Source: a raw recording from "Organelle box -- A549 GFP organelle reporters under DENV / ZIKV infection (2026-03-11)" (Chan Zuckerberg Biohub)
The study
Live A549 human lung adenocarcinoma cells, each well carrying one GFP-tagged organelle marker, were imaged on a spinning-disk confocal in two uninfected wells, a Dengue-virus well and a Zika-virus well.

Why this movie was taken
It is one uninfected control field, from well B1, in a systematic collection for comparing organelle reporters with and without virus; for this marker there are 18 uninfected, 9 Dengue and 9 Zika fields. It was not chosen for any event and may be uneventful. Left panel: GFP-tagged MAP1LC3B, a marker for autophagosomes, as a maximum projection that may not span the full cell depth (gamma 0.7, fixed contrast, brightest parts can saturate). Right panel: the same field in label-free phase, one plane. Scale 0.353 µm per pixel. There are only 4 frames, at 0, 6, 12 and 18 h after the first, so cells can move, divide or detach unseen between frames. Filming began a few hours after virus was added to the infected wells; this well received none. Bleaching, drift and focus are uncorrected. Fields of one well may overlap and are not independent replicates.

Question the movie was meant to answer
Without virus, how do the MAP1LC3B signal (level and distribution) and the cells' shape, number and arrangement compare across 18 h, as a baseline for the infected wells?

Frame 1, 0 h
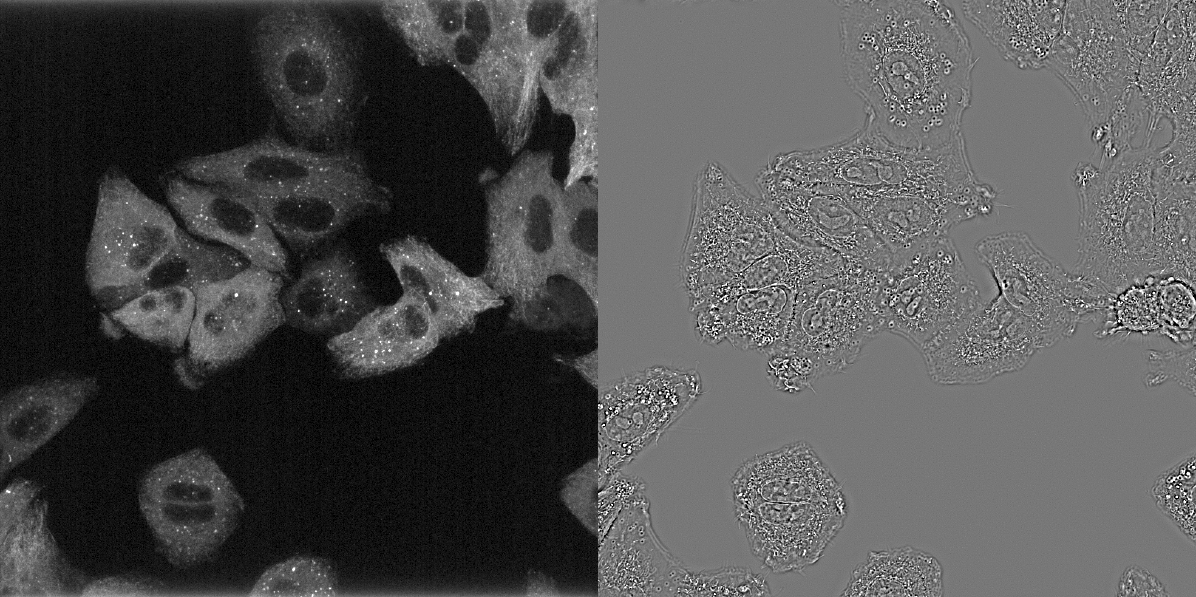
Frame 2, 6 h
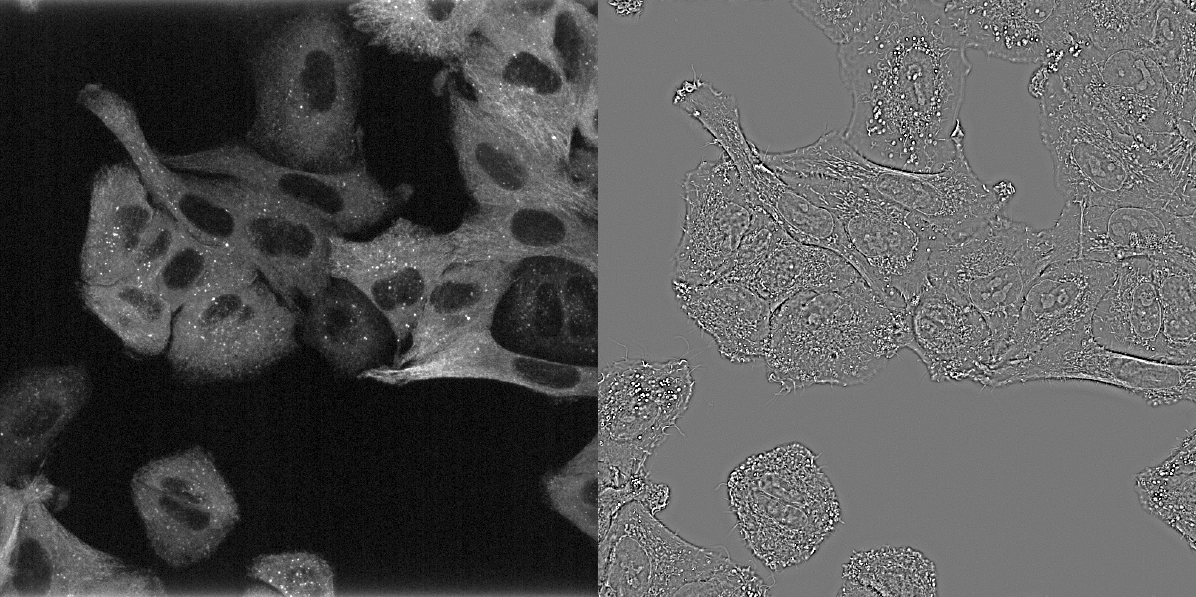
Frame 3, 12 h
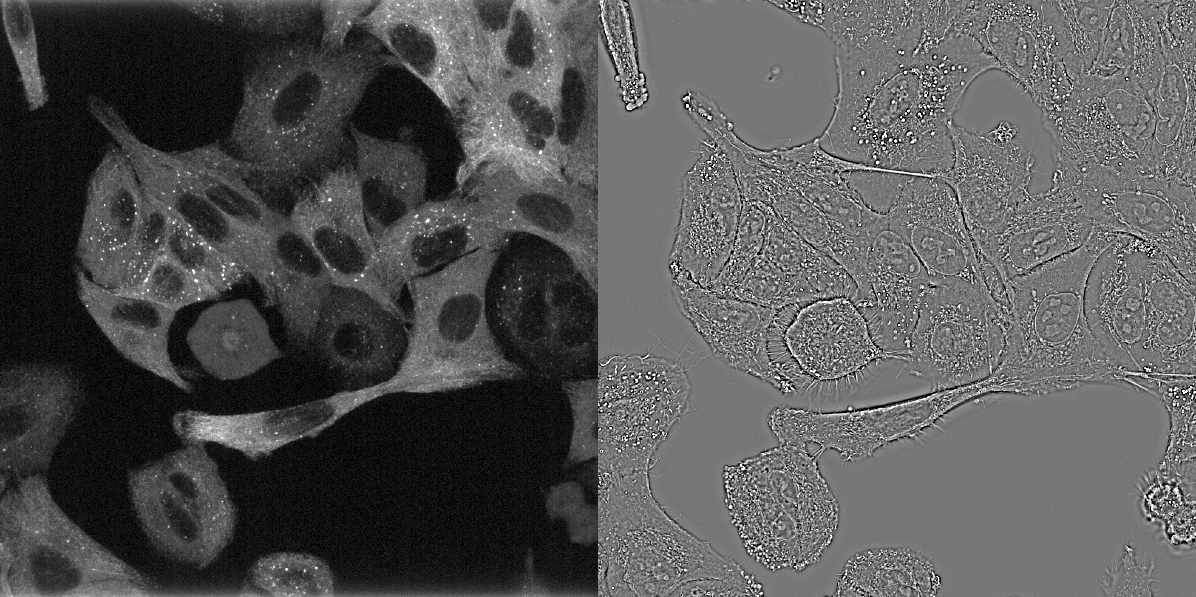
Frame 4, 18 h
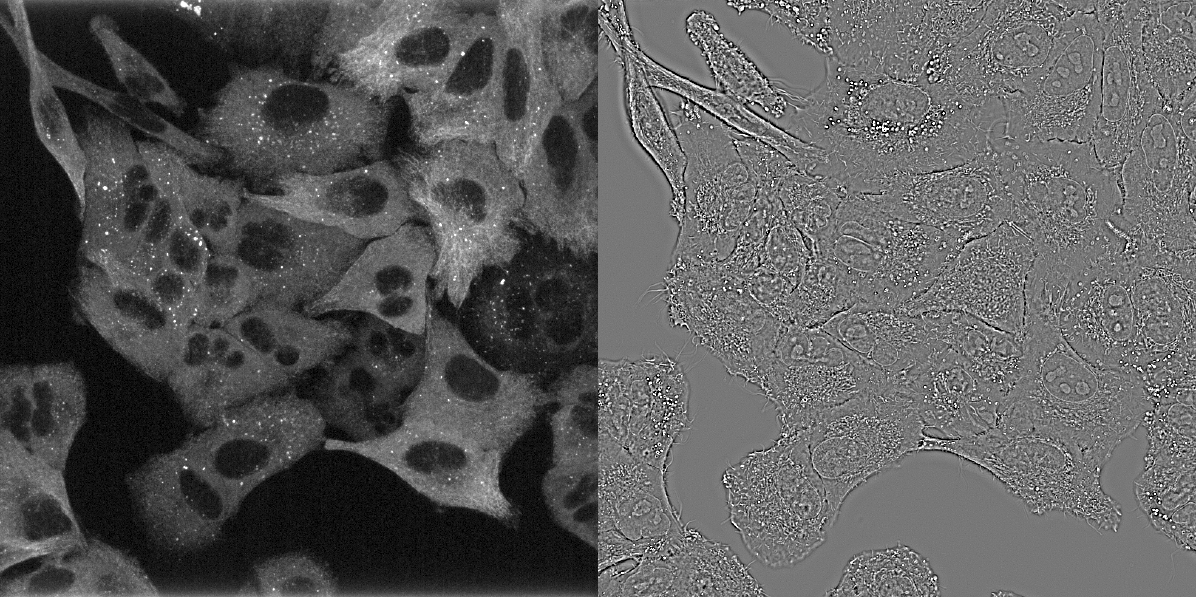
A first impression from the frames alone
Multiple or lobed LC3-poor nuclear bodies become common in an uninfected field between 12 and 18 h. Seen: several territories that mostly held single ovals at 12 h hold two or more round or notched LC3-poor bodies at 18 h. They include cells far from the one rounded cell, so the change is not confined to one family. Phase rims and nucleoli in the larger bodies favour nuclei over vacuoles. Established: missegregated chromosomes, mitotic slippage or failed cytokinesis can leave micronuclei or several nuclei. Inference: many cells may have passed through a faulty mitosis within one 6 h gap, through A549 instability, imaging stress or reporter stress. Nuclear deformation as the sheet closes is an alternative. It matters because the same look in infected wells could be misread as viral.

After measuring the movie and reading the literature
Lobed nuclei are ordinary in these untreated cells
In films of untreated lung cancer cells, lobed or split-looking nuclei were already present in the first frame and made up 38 of 98 nuclei scored across four fields, so their presence at 18 h is not shown to be a sudden wave of failed divisions.

The decisive tests, a DNA or lamin stain and tracking every few minutes, cannot be run here. What follows is about shapes outlined by missing LC3-GFP.

The first reader saw correctly that several cells at 18 h hold two or three rounded LC3-poor bodies or notched ones. Some larger bodies have phase rims and nucleolus-like spots, which favours nuclei over vacuoles. Brightness and sharpness are steady.

The idea of a new wave between 12 and 18 h is not supported. In the main field, scored as shuffled crops, lobed or multi-part forms were 4/10, 4/15, 2/21 and 6/22 at 0, 6, 12 and 18 h. The last step rises as claimed, but p=0.24, and 18 h is no higher than 0 h. In four uninfected fields the counts were 6/23, 12/28, 11/23 and 9/24, or 38 of 98. Here 0 h is lowest, so a modest early rise remains possible. Automatic counts of irregular bodies also rise, but they follow cell cover and include gaps. The scoring was semi-blind and by one scorer, and cells recur between frames. The forms also appear in all five other movies opened, two of them infected and unscored.

Could the projection produce it? Partly. A maximum projection lets cytoplasm over a groove draw a line across one nucleus. In one hand-picked 0 h cell, two dark bodies lie in what looks like one oval phase rim. But of 24 multi-part crops, 15 had no readable rim, 5 looked like one rim and 4 looked separate. Some cells therefore probably hold one lobed nucleus and others two nuclei or a small extra one. The share is unknown. Phase is one plane.

A link with division is also weak. The rounded cell at 12 h is followed by two neighbours with lobed nuclei, and another uninfected field has a similar pair. But of 8 rounded cells looked up 6 h later, 2 were followed by lobed or multi-part nuclei, 5 by smooth ones and 1 was unclear. Identity was not tracked, and three of the eight were in the Dengue field. The cause of lobing is untested.

Lobulated nuclei in carcinoma lines, including A549 under TGF-beta, are known (PMC11647624). The record does not mention nuclear shape. What is left is a practical caution from four uninfected fields: such nuclei occur without virus, so infected wells need scoring against controls before they are called viral.

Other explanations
1. A wave of faulty mitoses at 12-18 h (about 10 %). For: main field 2/21 to 6/22; the rounded cell at 12 h is replaced by two neighbours with lobed or multi-part nuclei; 4 of 9 readable multi-part crops look like separate bodies. Against: 18 h is not above 0 h. Of 8 rounded cells looked up 6 h later at the same place, by eye 2 were followed by lobed or multi-part nuclei, 5 by smooth-looking ones and 1 was unclear (3 of the 8 are in the DENV field, identity not tracked). Single faulty divisions are not excluded.

2. Deformation as the sheet closes (about 10 %). For: cell cover in the main field rises from 0.47 to 0.77. Against: lobed forms occur in sparse fields at 0 h. No density-matched test was made.

3. Cumulative imaging or reporter stress (about 5 %). Untested; no unilluminated or reporter-free control. Forms exist already in the first frame filmed, though that frame is not stress-free by design.

4. Vacuoles or gaps between cells (about 5 % as the main cause). Some larger bodies have phase rims and nucleolus-like spots. Small bodies, and the 15 of 24 crops with no readable rim, remain open. Gaps did enter the detector and were scored out.

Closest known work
PMC11647624 (opened at passages), the nearest: about 80 % of MDA-MB-231 nuclei are crumpled (about 60 %) or lobulated (about 20 %), and TGF-beta increases nuclear dysmorphia in A549 through vimentin. Same: lobulated carcinoma nuclei, including A549. Differs: fixed cells, lamin stain, TGF-beta, no LC3 time course. Its Fig. 5C caption says the A549 percentages are plotted; the figure was not viewed, so its untreated rate is not known to me.

PMC13761373 (opened at passages): nuclear blebs typically form within 12 h after mitosis in mouse fibroblasts. Differs: blebs, species, NLS-GFP.

PMC7072206 and PMC6505630 (openings only): nuclear reformation defects with TPX2 excess; micronuclei from lagging chromosomes. Differ in cell and cause.

Left as new: only a rough baseline count in this reporter line.

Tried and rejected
Automatic counts: low-solidity bodies rise in the main field from 4 of 16 to 13 of 46 objects, and in all three other uninfected fields the absolute number is higher at 18 h than at 0 h. This goes with the first reader, but it follows cell cover and includes gaps between cells, so it was used only to propose crops. My first draft gave division and projection as the main reasons; the added checks did not bear that out and both were narrowed. Focus, saturation and brightness drift were checked and set aside.

